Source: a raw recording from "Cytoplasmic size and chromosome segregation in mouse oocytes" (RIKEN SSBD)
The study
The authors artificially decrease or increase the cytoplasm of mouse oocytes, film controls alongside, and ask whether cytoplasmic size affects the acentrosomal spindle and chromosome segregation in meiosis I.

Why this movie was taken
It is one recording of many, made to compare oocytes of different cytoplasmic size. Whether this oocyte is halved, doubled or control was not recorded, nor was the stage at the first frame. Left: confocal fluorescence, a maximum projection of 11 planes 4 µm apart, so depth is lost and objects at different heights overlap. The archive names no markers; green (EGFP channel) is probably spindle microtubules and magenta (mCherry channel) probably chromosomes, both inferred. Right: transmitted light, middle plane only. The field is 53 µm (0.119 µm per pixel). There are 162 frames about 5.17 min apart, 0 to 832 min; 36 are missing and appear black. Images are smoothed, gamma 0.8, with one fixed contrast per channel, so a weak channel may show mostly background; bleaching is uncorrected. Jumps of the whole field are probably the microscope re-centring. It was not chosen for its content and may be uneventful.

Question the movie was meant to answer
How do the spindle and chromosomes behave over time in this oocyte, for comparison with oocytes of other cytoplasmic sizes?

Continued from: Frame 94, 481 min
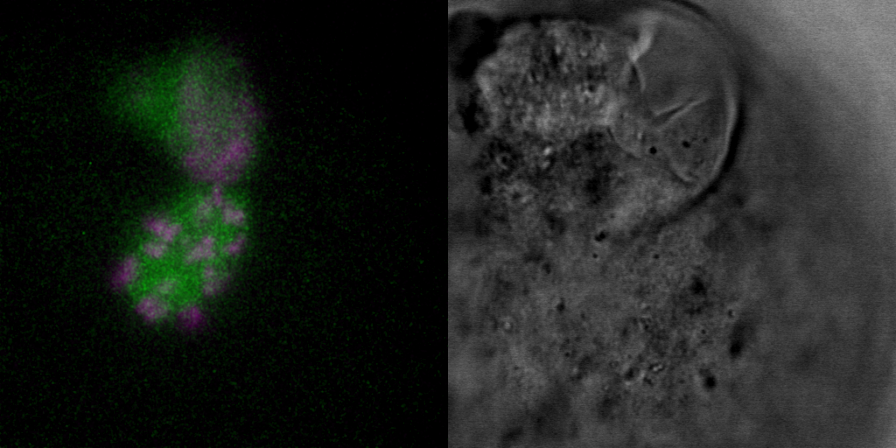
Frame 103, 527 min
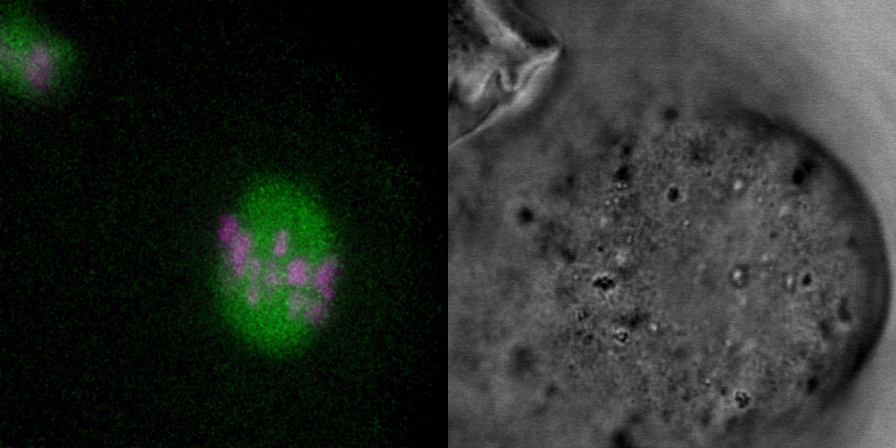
The oocyte is building a bipolar meiosis II spindle and beginning to gather its chromosomes at the middle, while the polar body and spindle come apart. The probable chromosomes are scattered over a rounded mass at 486 min and over an elongating barrel about 20 by 13 µm at 491–501 min. By 512 min they lie mainly along its flanks and middle, and by 527 min both ends are clear and a loose, oblique band crosses the middle. This is partial congression in prometaphase II, probably as kinetochores pull paired sisters toward both poles, not yet a metaphase plate.

The partner microtubule mass, still touching at 486 min, is separate by 491 min, and the gap widens to about 10 µm at 501 min and about 20–25 µm by 522–527 min. Its diffuse chromatin resolves into several clumps, supporting segregated homologues in a polar body. From 501 min a continuous oocyte edge runs beneath the folded polar body, so cytokinesis is probably complete, though abscission itself is not resolved. Turning of the oocyte could add to the widening gap, since its edge also sharpens in the middle plane.

The spindle centre lies roughly 19 µm from the visible cortex, farther than the subcortical position usual in MII, unless nearer cortex lies above or below the plane. That cortex curves tightly, perhaps indicating a small or deformed oocyte, but does not establish its size.

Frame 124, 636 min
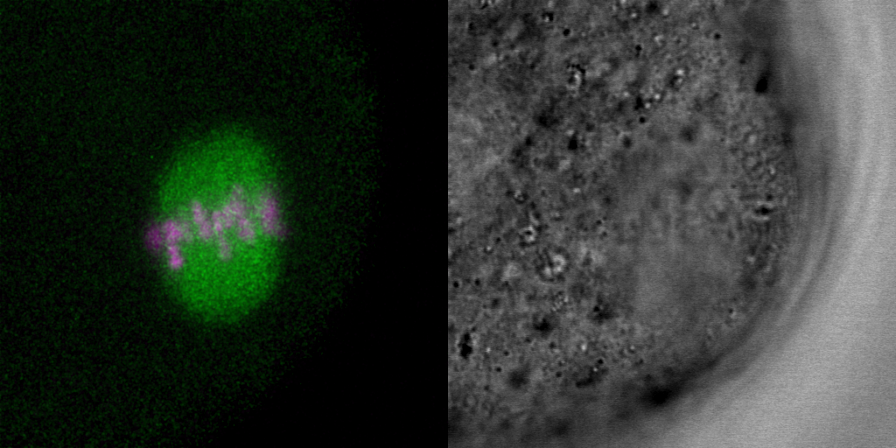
The oocyte reaches an approximate metaphase II alignment, as expected of a mature egg in arrest, but the plate loosens once before it recovers. The probable chromosomes, still loosely banded at 548 min, line up across the spindle's middle in a plate about 6 µm deep by 579 min. The band opens from about 600 min, and at 610–615 min the bodies spread over about 13–14 µm, with a few stretched rods well off the equator toward either pole. By 626–636 min they are back within about 10 µm, in a tilted band with a few bodies still off its line. The spindle keeps its length while the plate is open, so tilt alone does not easily explain it, and some chromosomes probably made real excursions along the axis. No two sets separate. Probably kinetochores hold sister pairs under opposing pulls while Emi2 keeps APC/C inactive, preserving cyclin B1 and centromeric cohesin.

The spindle lengthens slowly from about 20 to 23–24 µm at a steady 15 µm width, through growth or by levelling in projection. It lies roughly parallel to the visible cortex, still about 17–19 µm from it, with granular cytoplasm between; no migration is evident.

Its granule-free zone now lies in the middle plane beneath a broader cortical arc, so the tight curvature noted at 527 min was probably partly an off-centre section.

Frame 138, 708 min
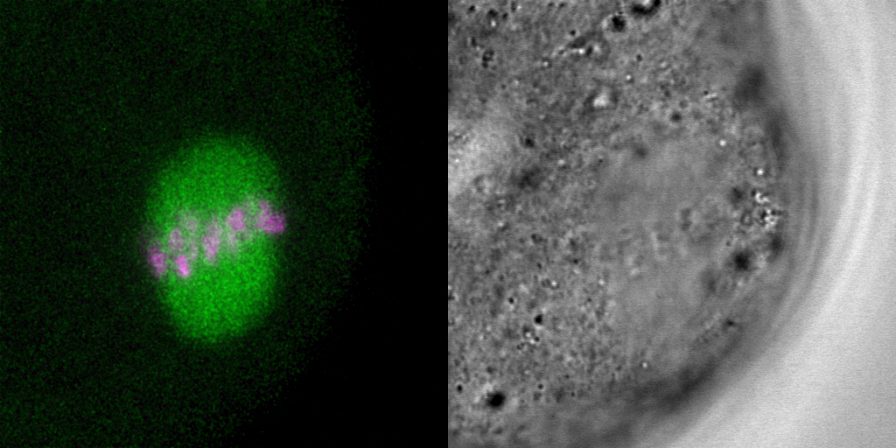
The oocyte continues to hold its probable metaphase II arrest, now for about two hours since the first plate at 579 min. No two chromosome sets separate and the probable microtubules stay strong, as expected if cyclin B1 and centromeric cohesin persist.

The plate is not rigid. At 646 min the probable chromosomes open into an oval about 10 µm deep with a sparse centre, while the spindle shortens to about 22 µm. By 672 min most form a narrow row with a straggler or two, and by 708 min a slanted band crosses a spindle about 25 by 16 µm. A ring-like plate rocking in projection explains the simultaneous changes, so some looseness noted at 636 min was probably tilt. Small kinetochore-driven oscillations could add to it.

A faint textured row crosses the granule-free zone in transmitted light, placing the chromosomes near the middle plane. Granules keep shifting in the cortical layer, but the spindle shows no clear migration through it.

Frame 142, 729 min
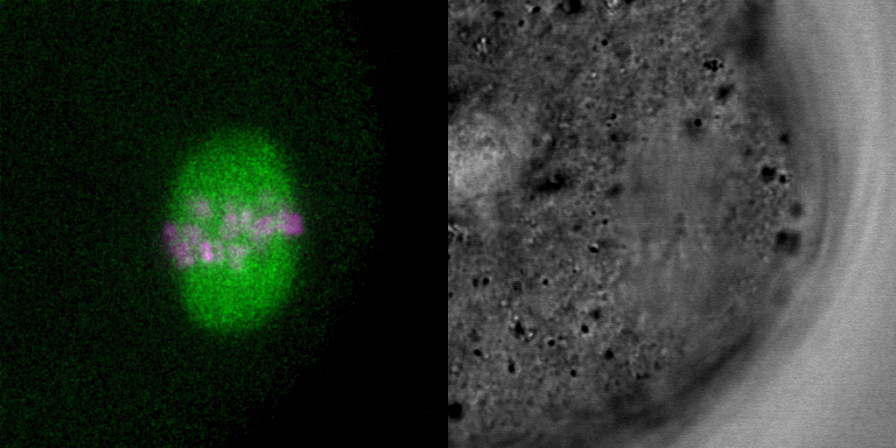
The oocyte keeps holding its probable metaphase II arrest, with little real change over these 20 minutes. The spindle stays about 24–25 by 15–16 µm, and the probable microtubules remain dense up to both broad ends, so there is no anaphase elongation or separation of two chromosome sets.

The plate still rocks gently. The slanted band of probable chromosomes turns to lie more squarely across the spindle, then by 729 min opens into two loose rows, about 8 µm deep together, that meet at the cortex-facing edge. A ring of chromosomes seen obliquely would give this pattern, which supports tilt over lost alignment. Small kinetochore-driven movements may contribute.

One compact body stays on the cortex-facing flank, beyond most of the microtubules but level with the equator. It is therefore probably at the plate's rim rather than uncongressed, although its attachment cannot be judged. The spindle shows no clear migration toward the cortex.

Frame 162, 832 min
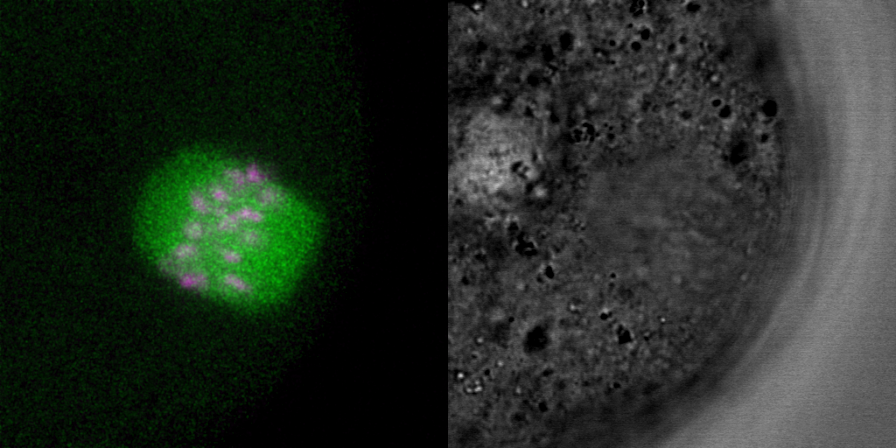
The oocyte turns its meiosis II spindle in place but does not start anaphase II. Over about 100 min the plate and spindle axis swing together by roughly 45–50°, so a spindle that lay nearly parallel to the nearby cortex now points one broad, slightly angular end at it, only about 4–5 µm away. The spindle's centre hardly moves, so this is rotation rather than migration. The pale cytoplasmic patch deeper in stays put, which argues against the whole oocyte rolling. Streaming or actin forces acting on the spindle are probable causes.

The probable chromosomes open from a band into an oval about 15 by 8 µm, with bodies still between its two edges and no doubling in number, while the spindle shortens to about 22 µm. A tilted ring fits better than separating sisters. Several bodies lie stretched along the axis, as if under bipolar tension.

The probable metaphase II arrest thus lasts about four hours, to the end of recording. Oocyte size remains unknown.

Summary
A mouse oocyte without centrosomes builds its meiotic spindle from microtubules nucleated around the chromosomes, probably with help from small organising centres. This oocyte held its germinal vesicle at 0 min and lost it between 41 and 52 min, probably as Cdk1 activity rose. An elongated spindle had formed by 124 min, reaching about 36 µm at 160 min with chromosomes scattered along its sides. They gathered by 248 min and came close to alignment at 305 min. The paired homologues probably separated between 351 and 357 min, when about 20 bodies became about 30 smaller ones. The cortex bulged at 362 min, then the division axis probably turned toward the line of sight, leaving one chromatin mass and a brightening midzone in view. The partner set showed faintly beyond the midzone at 403–419 min, again at 450–460 min, and at 481 min with a cortical dome that is probably the first polar body, so I favour completed segregation. The retained chromosomes entered meiosis II without a visible nucleus, formed a plate by 579 min that loosened briefly at 610–615 min, and stayed in probable metaphase II arrest until 832 min while the spindle turned toward the cortex.

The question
This movie answers the question partly. It shows the order and timing well: spindle assembly (72–160 min), slow but eventually near-complete congression (196–305 min), probable anaphase about 5 h after nuclear breakdown (351–357 min), a pinched midzone (434–460 min), a separate polar body (from 491 min) and a meiosis II spindle (481–832 min). It does not show whether segregation was accurate. The spindle tilted at 341 min, the sets overlapped at 357–367 min, the partner set was absent or only a blurred trace from 372 to 455 min, and chromosomes could not be counted reliably. It says nothing alone about cytoplasmic size, because the whole oocyte is never seen and its treatment is unrecorded. Comparison needs the other recordings with known sizes.

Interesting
1. The dividing spindle seemed to retreat from the visible cortex as the cortex bulged (362–388 min), although in other work the anaphase I spindle is driven into the cortex (PMC6168559). Its shortening, the partner set fading in and out beyond the midzone, and the dome seen over a blurred oocyte edge at 481 min suggest that the division axis turned toward the line of sight. I am moderately confident that turning contributed and unsure whether any true retreat occurred. Whole-depth imaging with a membrane marker would decide; myosin II or formin inhibition would then test the cause.

2. The meiosis II spindle lay roughly 17–19 µm from the visible cortex from 527 min, then turned by about 45–50° to point an end at it (729–832 min) without anaphase. In other work the arrested spindle is kept near and parallel to the cortex, and rotates after activation (PMC8448345). Spindle anchoring may be weak here, or a nearer cortex may lie outside the plane. Rotation is fairly certain, abnormal position is not. Full-depth imaging with an actin-cap marker, and formin or Arp2/3 inhibition, would help.

3. Chromosomes merged into one smooth mass (388–439 min), then separated into bodies by 455 min without a visible nucleus. Surface adhesion may briefly bundle them between divisions. I am fairly sure of the sequence, though blur contributes. Ki-67 perturbation and a lamin or nuclear-import reporter could test this.

